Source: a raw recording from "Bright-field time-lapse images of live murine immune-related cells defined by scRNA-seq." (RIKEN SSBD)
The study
The depositors filmed single live mouse cells in bright field (Nikon Ti2-E, 20x objective), then isolated each with an automated cell picker and assigned its type by single-cell RNA sequencing. One set covers three cell lines (T cell, leukemia, hematopoietic progenitor); the other covers primary peripheral blood mononuclear cells (CD4+ T, CD8+ T and B cells).

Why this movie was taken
It is one of many recordings in a collection pairing a live cell's appearance with its sequenced type, and was not chosen for any event. It shows one primary CD8+ T cell. There is no fluorescent marker: grey levels are optical contrast in one focal plane and depend on focus. No treatment, stimulus or control is recorded; medium, temperature and substrate are unknown. There are 30 frames, 1 min apart, 0 to 29 min. The field is a 32 x 32 µm crop, enlarged 4x (bicubic) from 100 x 100 pixels, 0.08 µm per pixel as shown, with fixed contrast and no frames dropped or averaged. The crop appears re-centred on the cell in each frame (inferred), so travel across the dish cannot be read.

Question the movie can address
What do the cell's outline, size and internal texture look like over 29 min, and do they change?

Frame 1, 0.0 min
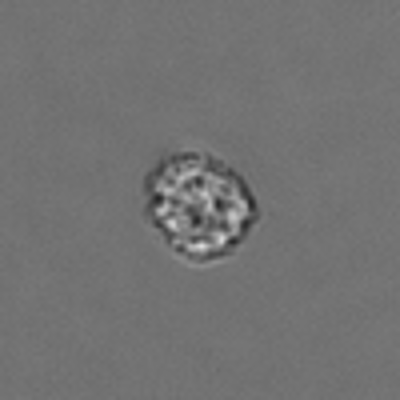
This single primary mouse CD8+ T cell, a blood lymphocyte, appears to be resting in a compact, nearly round state, with no leading lamellipod or trailing uropod. It is about 8 to 9 µm across including its dark rim, at or slightly above the usual size of a resting mouse lymphocyte; slight spreading or edge blur could account for the excess, so size alone does not show activation.

In such cells a large nucleus is known to fill most of the volume, with a thin shell of cytoplasm holding mitochondria and a few vesicles. Beneath the membrane, cortical actin and myosin keep the cell round. Chemokine or integrin signals can polarise this cortex within minutes, and antigen-receptor engagement can lead to spreading, but no stimulus is recorded here.

The outline is continuous but not smooth: it bulges slightly and comes to a small blunt point on one flank, probably a local ruffle or short protrusion. The mottled interior probably combines condensed chromatin, organelles and surface folds, which unlabelled optics cannot separate. The intact edge and absence of large blebs give no sign of death, though they do not prove viability.

The next 29 minutes test whether the cortex stays quiet, ruffles, polarises or blebs, and whether the texture rearranges; migration cannot be read from the re-centred crop.

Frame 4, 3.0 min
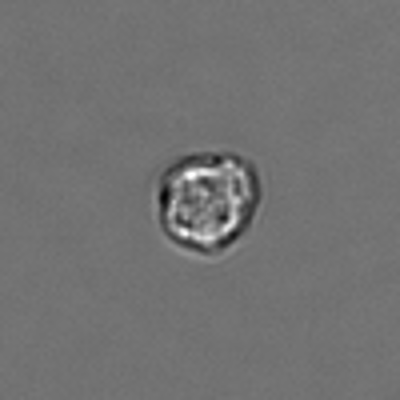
The T cell stays compact and unpolarised, but its surface is less quiet than "resting" suggested. The blunt point on its flank softens to a corner by 1 min, the margin is lobed and notched at 2 min, and by 3 min the cell is rounded again with a shallow point elsewhere on its edge. Short-lived bulges and folds fit local actin assembly and actomyosin pulling, which can reshape a lymphocyte's cortex within a minute. A loosely attached cell rolling would also move such features, and one frame per minute cannot separate the two.

The smooth rim with a bright inner band appears at 1 and 3 min, while coarse mottling appears at 0 and 2 min. That alternation probably owes much to focus, so it is not evidence that chromatin or organelles rearranged. The cell now measures about 8 µm across, slightly less than before, but the shift in edge contrast prevents reading this as volume loss. No lasting front or uropod has formed.

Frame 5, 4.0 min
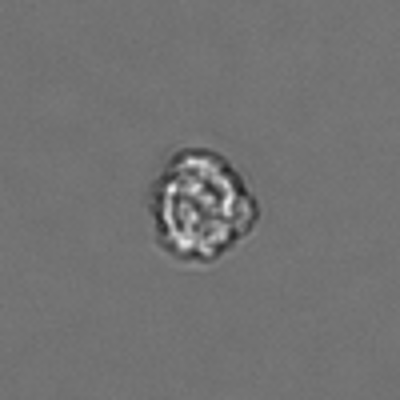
The T cell has pushed out a distinct local bulge on one flank, the clearest protrusion so far. It is about 3 µm wide at its base, rises roughly 1 µm beyond the body, and holds paler, less textured material than the body. That suggests organelle-poor cytoplasm, as in either a small bleb, where pressure lifts membrane off a weakened cortex, or a short actin-filled ruffle. Both can form in under a minute. Rolling could also have brought an existing fold into profile, since the shallow point seen at 3 min is no longer recognisable.

The opposite margin is now uneven and faintly frayed, perhaps from small surface folds, so the cortex is irregular in more than one place. A single bulge does not establish a front, and no uropod is visible.

Coarse mottling now appears together with the bright inner band of 1 and 3 min, so the two looks do not simply alternate; focus, surface folds and real rearrangement all remain possible. The cell spans about 8.5 to 9.5 µm, but this includes the bulge, and its projected area is almost unchanged, so it has not visibly swollen.

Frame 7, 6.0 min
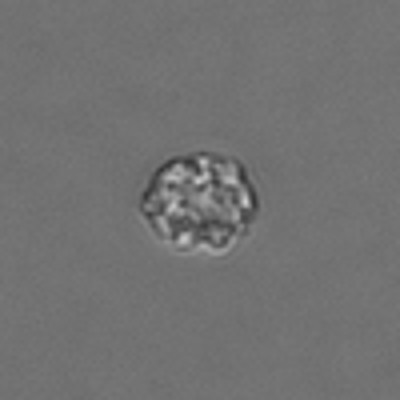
The T cell keeps remodelling its outline without settling on a front. The bulge of 4 min is no longer visible by 5 min, when the cell is boxier, about 8 by 9 µm, with flattened sides. By 6 min it is a broad dome about 9.4 by 8.4 µm, with two small lobes flanking a shallow notch and a blunt corner on the flank opposite the former bulge. Its long axis has turned by roughly a right angle, while its projected area changes little, so this is reshaping or tumbling rather than clear spreading.

The bulge's short life suits a retracting bleb, re-covered by contractile actomyosin, or a collapsing ruffle; rolling could also hide it. The notch could mark a local fold between protrusions, but that is a guess.

The texture at 5 min is finer, and the bright inner band of 4 min has largely faded, remaining weak at 6 min. Focus and changing surface folds may both contribute, so this does not show that organelles moved.

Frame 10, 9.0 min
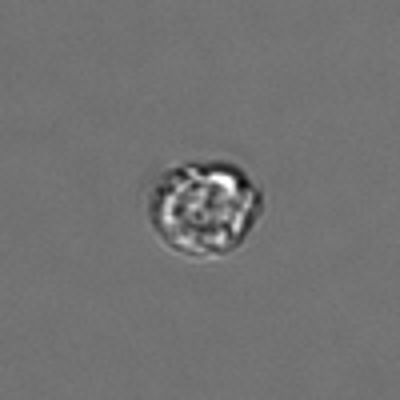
The T cell is still reworking its surface minute by minute without committing to a front. The notch of 6 min gives way at 7 min to one rounded lobe beside a shallow step, while the opposite flank looks frayed. By 8 min the lobe is gone and the cell is a smoother oblong, about 9.3 by 7.2 µm, with one flattened side; by 9 min it is rounder, about 9 by 7.7 µm, with a blunt point on one flank. Local actin protrusion followed by actomyosin retraction would explain this turnover, though tumbling could still contribute. The slightly smaller profile is not evidence of volume loss.

At 9 min a strong bright crescent lies beneath a thick dark stretch of margin next to the point. It may be a surface fold or bulge out of the focal plane, bending light strongly. Pale arcs surround a rounded inner region that could be the nucleus, but this is a guess, since edge optics can produce similar arcs.

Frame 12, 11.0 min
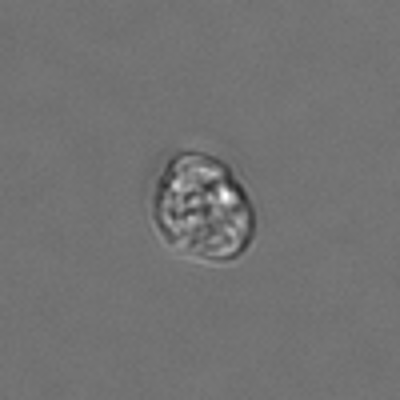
The T cell swings from an angular to a rounded shape within two minutes, still without a lasting front. At 10 min it draws out two corners, about 5 to 6 µm apart, with a straight to slightly concave edge between them. A cortex under tension between two protrusions or points of attachment would look like this, though attachment cannot be seen. By 11 min the corners are gone and the cell is a smooth egg, roughly 9.5 by 7.5 µm. Its narrower end is a broad cap set off by a shallow shoulder, perhaps a new bulge or the rounded remains of a corner.

Actomyosin pulling the protrusions back in would explain the rounding. Tumbling may contribute, but a rigid, nearly round cell turning over would not readily give such different outlines, so some real deformation is likely.

The strong crescent of 9 min is gone by 10 min, as expected of a passing fold or a focus effect. The pale arcs do not persist as a clear ring, which weakens the suggestion that they outlined the nucleus.

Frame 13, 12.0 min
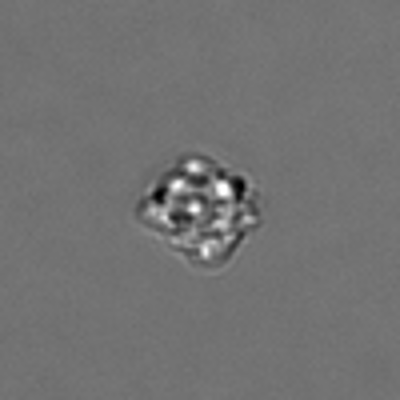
The T cell has changed from a smooth egg to an angular, many-lobed body within one minute, the strongest remodelling so far. Two flanks now extend in roughly opposite directions, one as a tapered point and the other as a small, uneven projection, while rounded lobes lie between them. The cell's longest span hardly changes, at about 9.5 to 10 µm, and its projected area stays close to 60 µm², so this is redistribution of the cell body rather than spreading.

Rolling alone would hardly turn the smooth egg into this shape, which strengthens the case for active deformation. Actin-driven ruffles or pressure-driven blebs, set against actomyosin contraction, could produce it. Protrusion on several sides at once means the cortex has no single dominant front.

Intense bright and dark patches, some paired near the margin, probably come from steep folds or lobes bending light, with focus contributing; they need not be new granules or condensed chromatin. Early apoptotic blebbing is possible, but one frame cannot show it: persistence or recovery will be the test.

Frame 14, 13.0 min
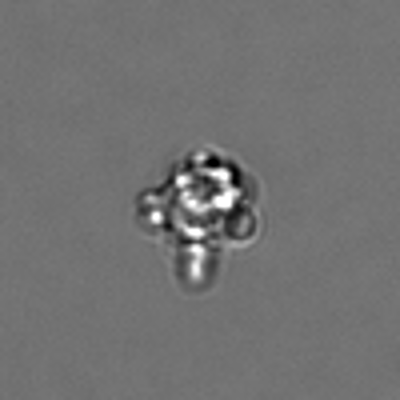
The T cell is now blebbing strongly: instead of smoothing out like earlier bulges, the lobed surface of 12 min has given way to separate, rounded protrusions. One flank carries a double-looking lobe about 3 µm across, and the opposite flank a clear, rim-bounded sphere of about 2.5 µm. Between them extends a blunt finger about 3.5 µm wide and 4 µm long. The longest span reaches nearly 12 µm and projected area grows by about a fifth, its first clear rise, while the central body narrows to roughly 6 by 7.5 µm, so cytoplasm has probably been pushed into the protrusions.

Strong actomyosin contraction would do this, squeezing cytoplasm out where membrane detaches from the cortex. Apoptosis is now a leading explanation: dying T cells are known to bleb dynamically and form large blebs [PMC4490561], and in fibroblasts caspase-cleaved ROCK1 drives the contraction [PMC8087448]. Non-apoptotic blebbing under stress remains possible without a death marker, and nothing has visibly detached. The intensely refractile core fits a compacting, folded body, but does not demonstrate chromatin condensation. Some earlier short-lived bulges may have been milder blebs.

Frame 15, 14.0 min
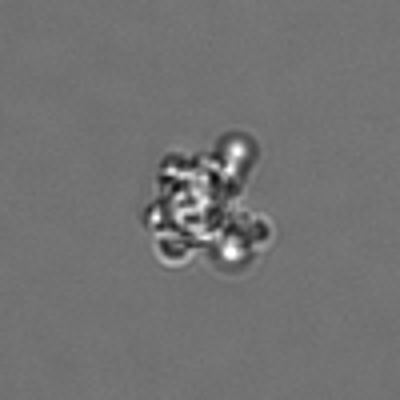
The T cell is still blebbing and has not rounded up again, so the disturbance has outlasted the brief bulges of the first 11 min. At least five rounded lobes, roughly 2 to 3.5 µm across, now surround the body, including a club-shaped finger about 4 µm long and a cluster of two on the same side. They differ in edge contrast, some bright-centred and others dark inside a bright rim, which suggests they project to different heights around the cell.

The finger of 13 min is no longer where it was. It may have retracted while new blebs formed, or the cell may have turned; at one frame per minute the lobes cannot be matched. Continued actomyosin contraction against a cortex failing at many sites would explain this.

Persistence strengthens apoptosis as the leading explanation, without proving it. The finger narrows toward its base but still appears joined, so fragmentation is not shown. The core's bright patches have broken into finer mottling, which gives no support to steady chromatin condensation.

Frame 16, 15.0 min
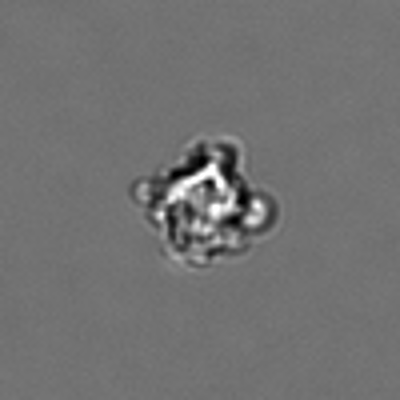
The T cell is still blebbing, but it has drawn part of its substance back toward the body. The club-shaped finger and the paired lobes of 14 min are no longer recognisable. Two rounded blebs, about 3 and 2 µm across, now sit on roughly opposite flanks, with a blunt, broad-based projection between them and a low, scalloped margin on the remaining side. The longest span is still close to 12 µm, so this is not recovery of the round form.

Such turnover suggests that cortical actin and myosin can still re-form under some blebs and pull them in while others inflate. That needs ATP, so it argues against simple passive rupture, but both apoptotic and stress-induced blebbing allow it. Turning of the cell could also hide some lobes.

The strong angular bright band beneath the dark margin probably marks a steep fold, like the crescent of 9 min; focus may contribute, and it does not show condensed chromatin. No fragment has visibly separated.

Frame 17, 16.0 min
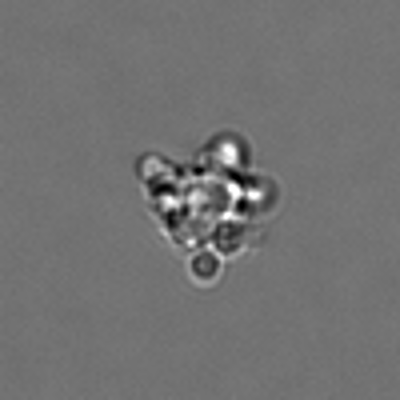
The T cell is still inflating blebs, and the contrast with 15 min suggests that expansion now outpaces retraction. The blunt projection between the two flank blebs has become, or been replaced by, a smooth dome about 3.5 µm across. Blebs remain on both flanks in similar places, so they may be the same ones persisting. On the formerly low, scalloped side, a nearly separate sphere of about 2.5 µm now meets the body at a narrow contact, beside a darker, mottled lobe.

Cytoplasm driven by actomyosin pressure through gaps in the cortex would produce this. The sphere's narrow base could be an early step toward shedding a vesicle or apoptotic body, but it still touches the cell. Its dark centre, unlike the bright-centred dome, probably reflects a different height rather than different contents.

The angular bright band has gone, as expected of a fold or focus effect. With the longest span now about 12.5 µm and no rounding up, apoptosis remains the leading but unproven explanation.

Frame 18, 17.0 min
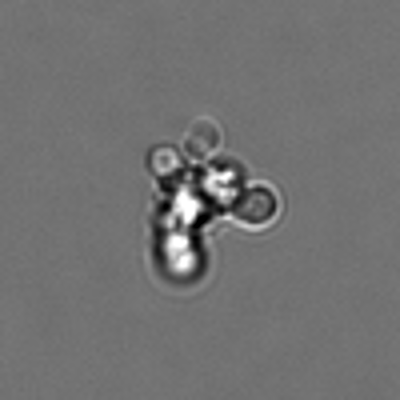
The T cell has lost its compact central body: its substance is now spread among a thick lobe and several rounded blebs, the most divided form so far. The mottled core seen at 16 min is replaced by a narrow, strongly refractile stretch about 4 to 5 µm wide. From it extends a blunt lobe of similar width and about 5 µm long, and the whole cell now spans about 13.5 µm. Strong actomyosin contraction could squeeze the body out this way, though turning may expose a different profile.

The nearly separate sphere of 16 min is gone from its place. It may have been retracted, absorbed into the thick lobe or turned elsewhere, and no free vesicle shows that it was shed. A pale, thin-rimmed bleb of about 3 µm on the opposite side may hold little besides fluid cytoplasm, or lie at another height.

Such division strengthens apoptosis as the leading explanation, but the parts still touch, and the nucleus cannot be located, so neither cell nor nuclear fragmentation is shown.

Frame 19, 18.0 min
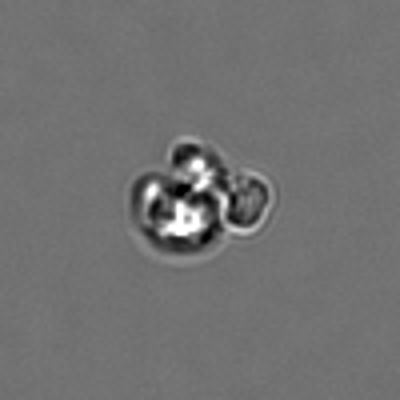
The T cell presents much of its substance as one body again within a minute, either because it has drawn its lobes in or because it has turned so that they overlap. The long lobe is replaced by a rounded mass about 7.5 by 7 µm, and the longest span falls from 13.5 to about 11.5 µm. The mass has a thick dark rim and an intensely bright, uneven centre, which suggests a deep stack as much as a smooth refilled body. The two small blebs at the opposite end are no longer distinct; they may have been retracted, merged into the broad lobe now there, or turned out of view.

Cortical actin and myosin re-forming beneath the protrusions could pull them in; in other cells a bleb is retracted over about 1 to 2 min [PMC4632591]. That would need ATP and a working cortex. The flank bleb remains in a similar place but is larger, about 3.5 by 4.5 µm, less round and faintly grainy. If it is the same bleb, it may have gained cytoplasm or begun to wrinkle, though two overlapping blebs would look similar.

A real recovery would weaken the case for imminent fragmentation, but one frame cannot show it, blebbing continues, and apoptotic cells can also retract blebs.

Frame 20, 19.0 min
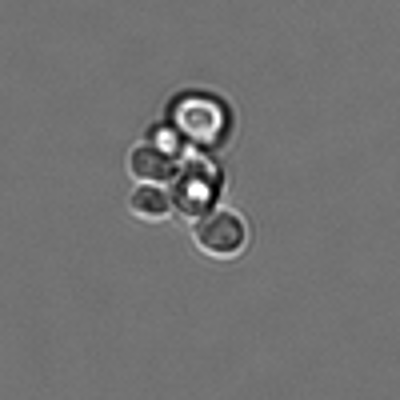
The T cell is laid out as at least six rounded parts, so the single mass of 18 min was either very brief or partly lobes seen on top of one another. The 7.5 µm mass is gone. Its substance is now probably shared between a lobe about 5 µm across at one end, a strongly refractile middle part of about 4 by 5.5 µm, a 4 µm lobe at the other end, and three smaller lobes on one flank. The longest span is nearly 14 µm, about equal to or slightly above that of 17 min.

Actomyosin squeezing cytoplasm through several weak points would divide the cell this way, and the form resembles apoptotic cells breaking into membrane-bound bodies, which keeps apoptosis as the leading explanation. The paler lobes may hold mostly cytoplasm, while the large end lobe or the middle part may hold nuclear material; both are guesses, since height alters contrast.

The smallest paler flank lobe is set off by a bright fringe and may be joined only by a thin neck, but the parts remain clustered, so detachment is not shown.

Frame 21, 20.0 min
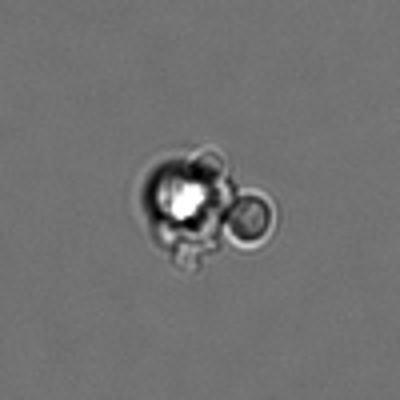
The T cell's lobes have probably come to lie on top of one another rather than fused back into one body. The span falls from nearly 14 to about 10.5 µm, but the compact part is not a smooth cell: a dark-rimmed, intensely bright sphere of about 5.5 to 6 µm sits off-centre over duller, ragged material. It resembles the ringed end lobe of 19 min, so it may be that lobe turned over the middle part. Actomyosin contraction could also have gathered some lobes within a minute, so real shortening is not excluded. The extreme brightness suits a thick, steeply curved stack and does not show condensed chromatin.

Blebbing has not ended. A round, rim-bounded bleb of about 4 µm meets the body at a narrow contact, perhaps the similar-sized end lobe of 19 min. Nearby, a pale, thin-rimmed bleb of about 2.5 µm probably holds mostly fluid cytoplasm. A ragged tuft on another side is new in character; it may be wrinkled membrane from a collapsing bleb. No free piece is visible nearby. Apoptosis remains the leading explanation, but completed fragmentation is not supported.

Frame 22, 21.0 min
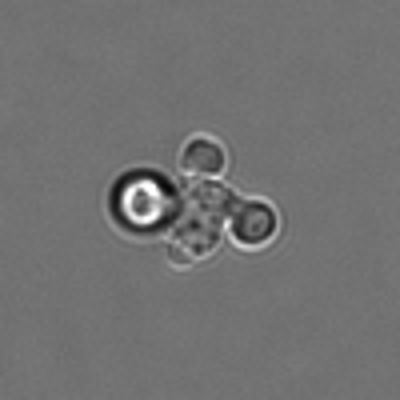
The T cell is again spread into distinct rounded parts, which strengthens the view that lobes lay stacked at 20 min rather than having truly regathered. Its span returns to about 13.5 to 14 µm: a smooth, strongly refractile sphere of about 5.5 µm, probably the bright sphere of 20 min, now sits beside a mottled middle part of roughly 4.5 by 6.5 µm. Turning would expose the parts in this way, though actomyosin could also have squeezed the sphere farther out.

The 4 µm bleb stays in a similar place and joins the middle part through a short neck, so it has probably persisted. The neighbouring pale bleb has probably filled from 2.5 to about 3.5 µm, and a smooth thin-rimmed bleb replaces the ragged tuft, perhaps by re-inflation.

Dark specks in the middle part may be crowded organelles or chromatin pieces, while the sphere may hold nuclear material; neither can be identified unlabelled. Sorting into such parts fits apoptosis, but they still touch, and none is shown to have detached.

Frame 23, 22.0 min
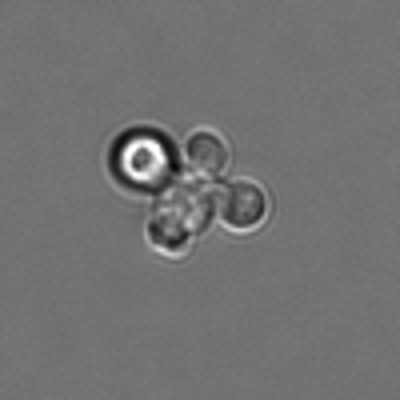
The T cell keeps its divided form for the first time since fragmentation-like shapes appeared, so this arrangement is more stable than the minute-by-minute gathering and spreading before it. The strongly refractile sphere remains about 5.5 µm across, and the 3.5 and 4 µm blebs persist, with the whole cluster still spanning about 13.5 µm. Slower cortical turnover could hold these parts in place, but one interval cannot show that contraction is failing.

Remodelling continues in the middle part. The sphere has swung toward the smaller bleb, probably by bending or turning at its contact. At the opposite end, a dark-edged, lumpy lobe replaces the thin-rimmed bleb, perhaps because denser cytoplasm was pushed into it or because the middle part turned. The separate dark specks of 21 min have given way to bright patches and a dark crescent, so they are not evidence of stable chromatin pieces. Persistent division fits apoptosis, but the parts still touch.

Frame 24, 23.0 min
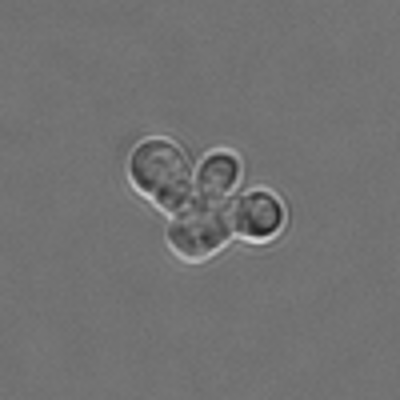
The T cell keeps its four-part layout for a second minute, but the parts now look more openly continuous with one another. The two smaller blebs persist at about 3.5 to 4 µm, and the whole cell still spans nearly 14 µm. The former sphere is replaced in the same place by a club about 4.5 µm wide and 6 to 7 µm long, which tapers into the body through a broad base. A lobe lying at another height has probably tipped into the focal plane, though cytoplasm flowing through its base could also have lengthened it.

Refractility drops across the whole cell, not only in the sphere, and every part now shows the same dark interior inside a bright rim. The cluster has therefore probably settled with all its lobes at one height, and the sphere's earlier brightness gives no support to dense nuclear contents. A leaking membrane would also lower contrast, but the crisp rims and lack of obvious swelling make settling or focus likelier.

The lumpy end lobe is now a smooth, blunt one about 5 µm wide, so the cortex may still be remodelling. Dark specks there and in the club remain unidentified. Lasting division fits apoptosis, but the broad junctions argue against completed fragmentation.

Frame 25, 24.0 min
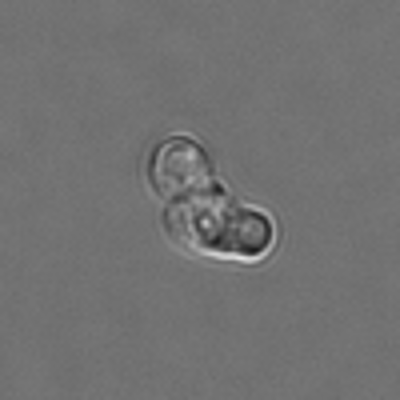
The T cell's four-part form lasts only through 23 min: it has either folded into a shorter chain of three parts or rolled so that some lobes lie over others. Its span falls from nearly 14 to about 12.5 µm, and its projected area is visibly smaller. The bleb between the club and the other bleb is no longer in profile, leaving a small dark wedge near its former base. Actomyosin could have pulled it in, but a ring about 2 µm across with a bright centre, now over the middle part, may be a bleb seen end-on.

Turning is likely because edge contrast now differs along the chain: the former club, a rounded lobe of about 5 µm, has a dark rim with a pale inner band, while the persisting 4 µm bleb stays dark inside a bright rim. The parts therefore probably lie at different heights, and the lobe's paleness does not show leakage. The parts remain joined and nothing lies free nearby, so apoptosis still leads without demonstrated fragmentation.

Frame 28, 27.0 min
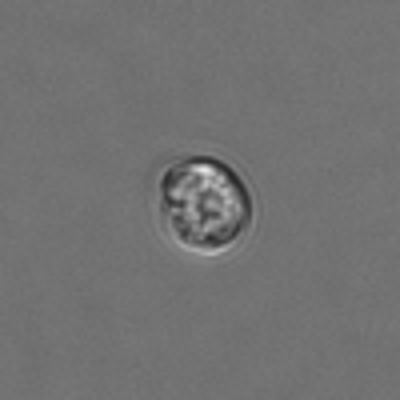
The T cell has gathered into one compact, nearly round body, and this time it did so progressively over three minutes. By 25 min the necks have filled and the chain is an oblong of about 10.5 by 6 µm, with the 4 µm bleb pressed against its end. By 26 min that bleb is only a low shoulder on a 9 by 7 µm oval, and by 27 min the cell is about 7.5 to 8 µm across, with no bleb in profile and a notch on one flank.

Cortical actin re-forming under the blebs, with myosin pulling them in, would return cytoplasm to the body this way, and the pace fits the 1 to 2 min known for bleb retraction in other cells [PMC4632591]. A chain tipping end-on could also shorten steadily, as the misleading body of 20 min warns; the inner ring and notch may be overlapping lobes or folds.

If the rounding is real, it does not by itself decide the cell's fate. Stressed neuronal cells can recover fully from profound blebbing once the stress is removed [PMC10329692], but apoptotic blebbing also ends. Non-apoptotic blebbing therefore becomes a serious alternative to apoptosis. The smaller profile does not establish volume loss.

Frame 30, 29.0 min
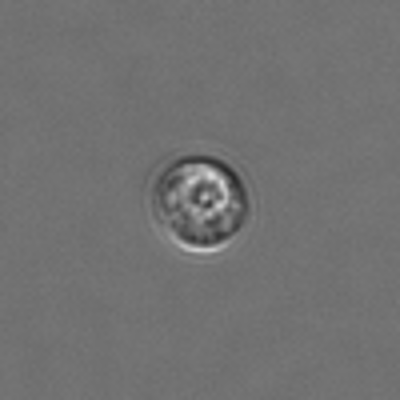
The T cell completes its rounding and falls nearly still: the notch of 27 min grows shallower by 28 min and is gone by 29 min, leaving a smooth, nearly circular body about 7.4 µm across. Successive compact frames make real regathering more likely than a chain seen end-on, whose profile should be only 5 to 6 µm wide. A sphere of this size could also roughly hold the lobes measured at 21 min, so no large loss of material need be assumed.

The stillness is new. From 27 to 29 min the outline and internal pattern change little, with an inner ring staying in nearly the same place, whereas the cell reshaped every minute before it blebbed. Actin and myosin may have re-formed a continuous cortex, drawn the blebs in and then quietened. A dying cell whose contractions have run down could look just as still, so the ending favours neither reversible blebbing nor apoptosis. The profile covers roughly a fifth less area than at 0 min; loss of folds, less spreading or water loss could each contribute.

The off-centre ring may be a surface fold, the nucleus or sphere optics. No lasting front formed over the 29 min, no fragment was seen to detach, and the trigger remains unknown.

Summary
A blood CD8+ T cell keeps its shape through an actin-myosin cortex beneath a folded membrane. Local actin assembly pushes the surface out and myosin pulls it in; where membrane detaches from cortex, pressure inflates blebs.

From 0 to 11 min this cell stayed compact, about 8 to 9.5 µm across, while small bulges and corners came and went without a lasting front. At 12 min it became angular and many-lobed, and by 13 min it was blebbing strongly. From 14 to 20 min blebs inflated and disappeared within single minutes, probably through cortical failure and repair, although turning and stacking hid some lobes, especially at 18 and 20 min. It spanned about 14 µm at 19 min. From 21 to 23 min it held a divided form of joined lobes, which shortened at 24 min and gathered from 25 min. By 29 min it was a smooth, nearly still sphere of about 7.4 µm. Non-apoptotic blebbing and apoptosis whose blebbing has ended both remain possible.

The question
The movie answers clearly for outline, partly for size and poorly for texture. The outline changes greatly, from compact with a slightly irregular surface (0, 11 min), through many blebs (16 min) and joined lobes (21 min), to a smooth sphere (29 min). Longest span rises from about 9.5 to nearly 14 µm, then falls to about 7.4 µm. Projected area stays near 60 µm² until 12 min, rises to about 75 to 95 µm² from 13 to 23 min, and ends near 47 µm². The final profile is thus roughly a fifth smaller than the first, but unknown depth prevents a reliable volume. Texture shifts from mottled to strongly refractile lobes, loses that refractility at 23 min, and ends mottled with an off-centre ring. Focus, folds and height affect it, so it does not establish nuclear or organelle change.

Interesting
1. The cell switched from mild ruffling to violent blebbing between 11 and 13 min. A threshold rise in contractility, or weakened membrane-cortex attachment, could cause this. The switch is certain, its cause unknown. It is not unique: a CD4+ T cell of the same collection (plate6_63) stays round for about 15 min, then divides into joined lobes with a similar ringed sphere. Three other CD8+ cells change shape as strongly but with ruffling fronts and narrow tails. Imaging calcium and active caspase-3, with ROCK or caspase inhibitors and varied light exposure, would separate stress from apoptosis.

2. The cell ended rounder, smoother, smaller in profile and much stiller than it began, so it did not simply return to its starting state. Loss of surface folds and water, as in apoptotic volume decrease, could explain this; so could a relaxed, re-formed cortex. I am confident of the smoothing and smaller profile, less of volume loss. Stillness alone does not mean death, since another round T cell (plate8_55) also changes little between minutes. Volume imaging, annexin V, a viability dye and longer recording would test it.

3. At 21 min the lobes differed: a speckled middle, a refractile sphere and smoother blebs. Blebbing may sort organelles from fluid cytoplasm; dying monocytes are known to exclude the nucleus from some fragments [PMC4490561]. Confidence is low here, since height alters contrast and the sphere's refractility did not last. Three-dimensional imaging with DNA, mitochondrial and membrane dyes would test it.

